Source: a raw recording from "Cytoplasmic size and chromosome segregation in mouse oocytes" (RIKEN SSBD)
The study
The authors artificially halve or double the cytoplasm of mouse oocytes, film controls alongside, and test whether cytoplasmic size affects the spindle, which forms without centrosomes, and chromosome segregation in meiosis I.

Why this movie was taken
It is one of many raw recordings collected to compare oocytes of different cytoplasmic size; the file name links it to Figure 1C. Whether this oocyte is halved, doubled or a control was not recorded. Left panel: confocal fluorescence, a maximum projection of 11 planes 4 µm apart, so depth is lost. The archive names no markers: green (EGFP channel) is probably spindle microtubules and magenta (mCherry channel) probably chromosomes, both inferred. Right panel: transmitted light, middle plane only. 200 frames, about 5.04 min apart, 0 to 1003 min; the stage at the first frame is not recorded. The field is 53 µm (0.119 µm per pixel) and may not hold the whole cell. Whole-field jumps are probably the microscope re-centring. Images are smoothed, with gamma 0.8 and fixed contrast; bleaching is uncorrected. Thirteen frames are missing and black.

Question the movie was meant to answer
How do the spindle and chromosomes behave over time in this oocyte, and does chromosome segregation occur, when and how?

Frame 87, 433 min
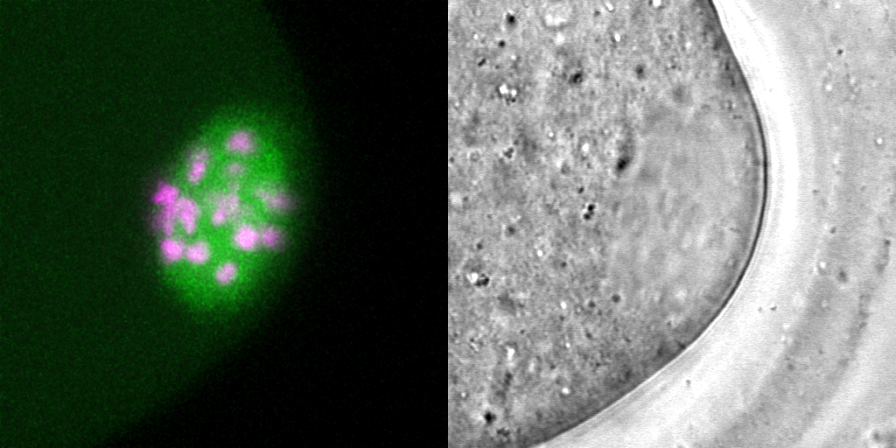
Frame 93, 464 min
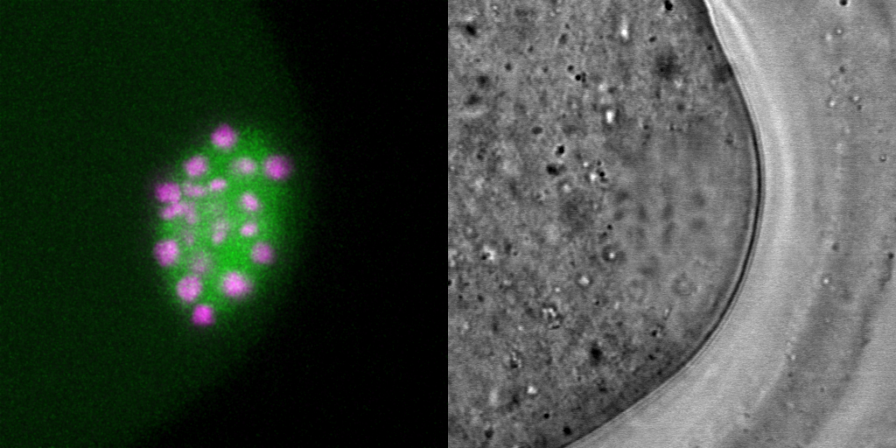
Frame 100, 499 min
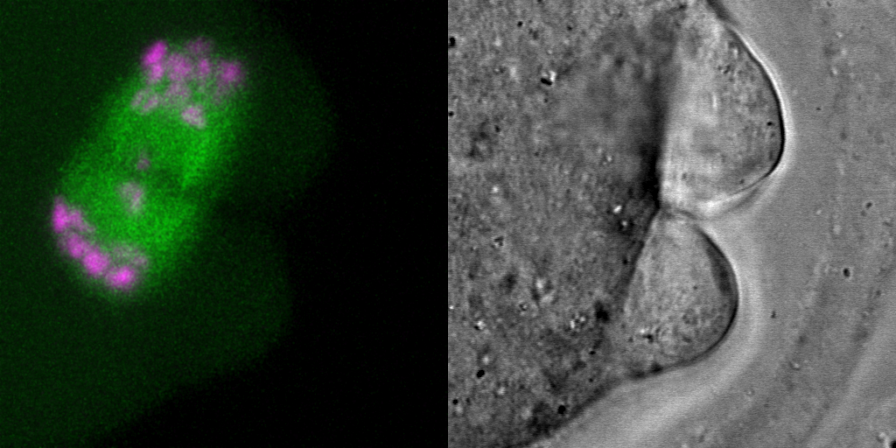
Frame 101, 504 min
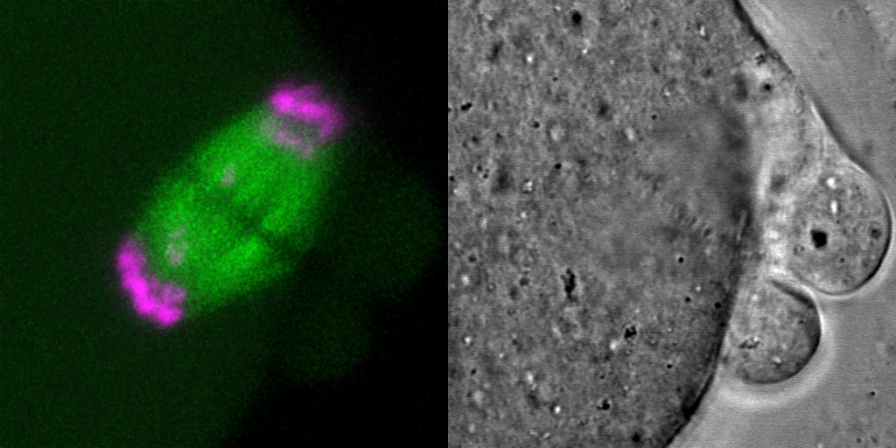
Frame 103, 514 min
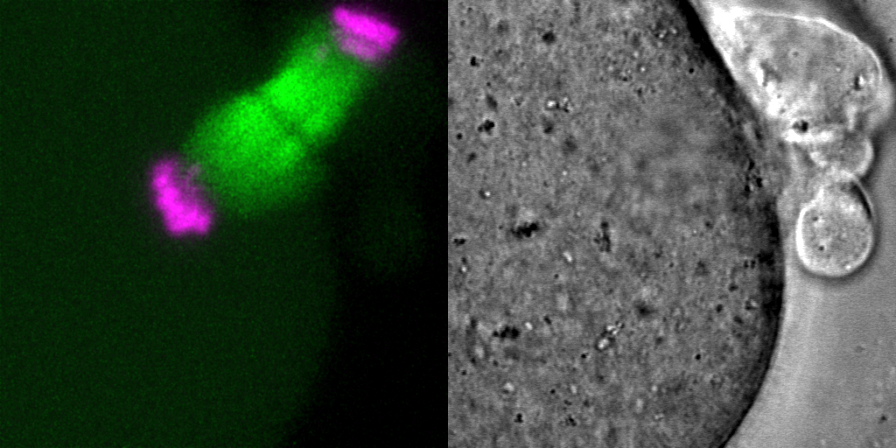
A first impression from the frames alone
Chromosomes align, scatter to both spindle ends, then realign on a spindle of unchanged length. Frames: the notes measure a 14-15 µm band at 438-444 min, scattering over about 23 µm by 454-464 min with bodies at both ends and many in the middle, then a 12-13 µm band by 489 min. The microtubule mass stays 23-24 µm long, so turning end-on does not explain the scattering. About 18-20 bodies are countable, which fits intact bivalents better than early homologue separation. Known: mouse oocytes correct many kinetochore attachments late in meiosis I. Inference: a near-synchronous loss suggests a spindle-wide change, such as a burst of attachment release or a change in polar ejection force, rather than independent errors.

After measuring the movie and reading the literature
Egg chromosomes gather, spread and regather before dividing
In one of four filmed mouse egg cells, the chromosomes drew into a loose band, spread along the spindle over about 25 minutes and regathered just before being pulled apart; flattened images cannot say whether they truly scattered or the spindle partly tipped.

The test this finding most needs, positions in the z-stack, cannot be run: these movies are flattened, and flattening could have produced the apparent scattering. A substitute, fitting rigid rotation to tracked chromosomes, failed its control: simulated and real tipping gave the same range of residuals. I withdraw it.

What is seen, in 1 of 4 cells, is this. Paired chromosomes gathered into a loose band, spread along the spindle, regathered, and were pulled apart one frame later. Their spread along the long axis went from 3.1 µm (SD, frame 88) to 5.8 (frame 93) and back to 3.2 (frame 98), while the microtubule mass stayed 23-25 µm long. No frame from 87 to 99 is missing and exposure is steady.

The first description needs trimming. Chromosomes were already spread before frame 87, so the band was a first brief gathering, looser than the tight plates in the other movies. Spreading took about 25 minutes. It was partial: detected bodies more than 4 µm from the middle rose from 4 of 15-18 to 10 of 19-20. "Near-synchronous" and "whole set" are too strong.

Real movement is favoured (about 60%). When the spindle in movie L31 tipped, its outline shrank from about 25 to 16 µm; this one did not shrink. Chromosome features in transmitted light were still stretched along the axis at frames 91-92, when most spreading had occurred.

Tipping remains possible (about 30%). The curve is smooth and symmetric. At frames 93-94 the features looked as round as in the end-on control, about twice as many lay in the middle plane, and the green area fell about 10%. Against it, the spindle would have to be unusually flat.

None of the 3 other movies repeats the sequence just before anaphase, and one of them never divides. L11 has a weaker rebound during first elongation. The cell is larger than L31 and L11, but its treatment is unknown, so no link to cytoplasmic size can be claimed.

The proposed causes, a burst of attachment release or altered ejection force, are untested. The source abstract already ties large cytoplasm to poor biorientation and misaligned anaphase; the full paper could not be opened. The nearest paper I opened, PMC7125192, reports misalignment before anaphase I on otherwise normal spindles, and PMC12457643 notes chromosome oscillations in oocytes. What is left is one example of unstable alignment, a known kind of behaviour, worth checking in three dimensions.

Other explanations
1. Tipping, so that a wide plate was seen edge-on, then face-on, then edge-on (about 30%). FOR: smooth symmetric curve, round features at 93-94, mid-plane features 16-17 per frame against 7-8 at 88-90, green area down about 10%. AGAINST: a constant outline needs an unusually flat spindle, about 24 µm in two directions, not seen in the other movies; axial elongation persists at 91-92; 12-16 mid-plane features were also present at 82-85. A rigid-rotation fit to automated tracks (residual 0.63-0.91 µm) does NOT count against tipping: simulated true rotations gave 0.42-1.16, simulated independent motion 0.43-0.59, and real tipping in L31 0.56-0.96.
2. Spindle-wide synchronous release or ejection-force change (at most 15%, a subset of the best explanation). FOR: several bodies spread in the same 25 min. AGAINST: gradual, partial, no reporter.
3. Threshold, exposure, dropped-frame or splice artefact (below 3%). AGAINST: visible in consecutive frames, steady levels, robust contours.
4. Early homologue separation (about 5%). AGAINST: 15-20 bodies, no doubling, regathering before anaphase.

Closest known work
Nearest opened: PMC7125192 (soft mouse oocytes; passages read). Same: chromosomes misaligned before anaphase I despite normal spindle assembly, including 21% of controls in one comparison. Differs: a failure to align under altered cortex, with no temporary gathering then spreading in the passages read. Left as possibly new: only the brief gather-spread-regather sequence, in one cell, in projection.
PMC12457643 (Kif11; passages read): similar EGFP-Map4/H2B-mCherry imaging; states that chromosomes oscillate in oocytes, more in the inner equator (citing Takenouchi 2024), and discusses polar ejection force. Differs: no collective spreading in passages read.
PMC7253481 (Prc1; passages read): depletion delays bipolarization and increases misalignment. Differs: a perturbation.
PMC8003821 (review; passages read): attachment elimination and oscillation, mainly fission yeast.
PMC12214816 (abstract only): bipolarization before stable attachment. PMC6680117 (abstract only): meiosis II attachment correction.
Not opened: Kyogoku & Kitajima 2017 (abstract only); Kitajima 2011 Cell (cited), error-prone biorientation in meiosis I, probably the closest of all but a lead only.

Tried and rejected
Rigid-rotation and rank fits to automated tracks: withdrawn as evidence after a control; neither simulated nor real tipping is separated from independent motion. Links were not hand-verified.
Transmitted-light elongation as a tilt gauge: separates edge-on from end-on controls as a group (L11 0.54, L31 edge-on 0.28, L31 end-on 0.13), but is mixed here: against tipping at 91-92, end-on-like at 93-94 and weak at 95-98 (0.25).
Contour-threshold test of length: robust.
Circle fits for cell size: about 34-37 µm radius where good in this cell, with spuriously smaller values elsewhere, against 28-30 (L31) and about 29-32 µm (L11); class unknown; L33 fit failed.
Rebound search in all four movies.
Searches for earlier reports of transient dispersal: no direct match; absence from open PMC searches is weak evidence of novelty.

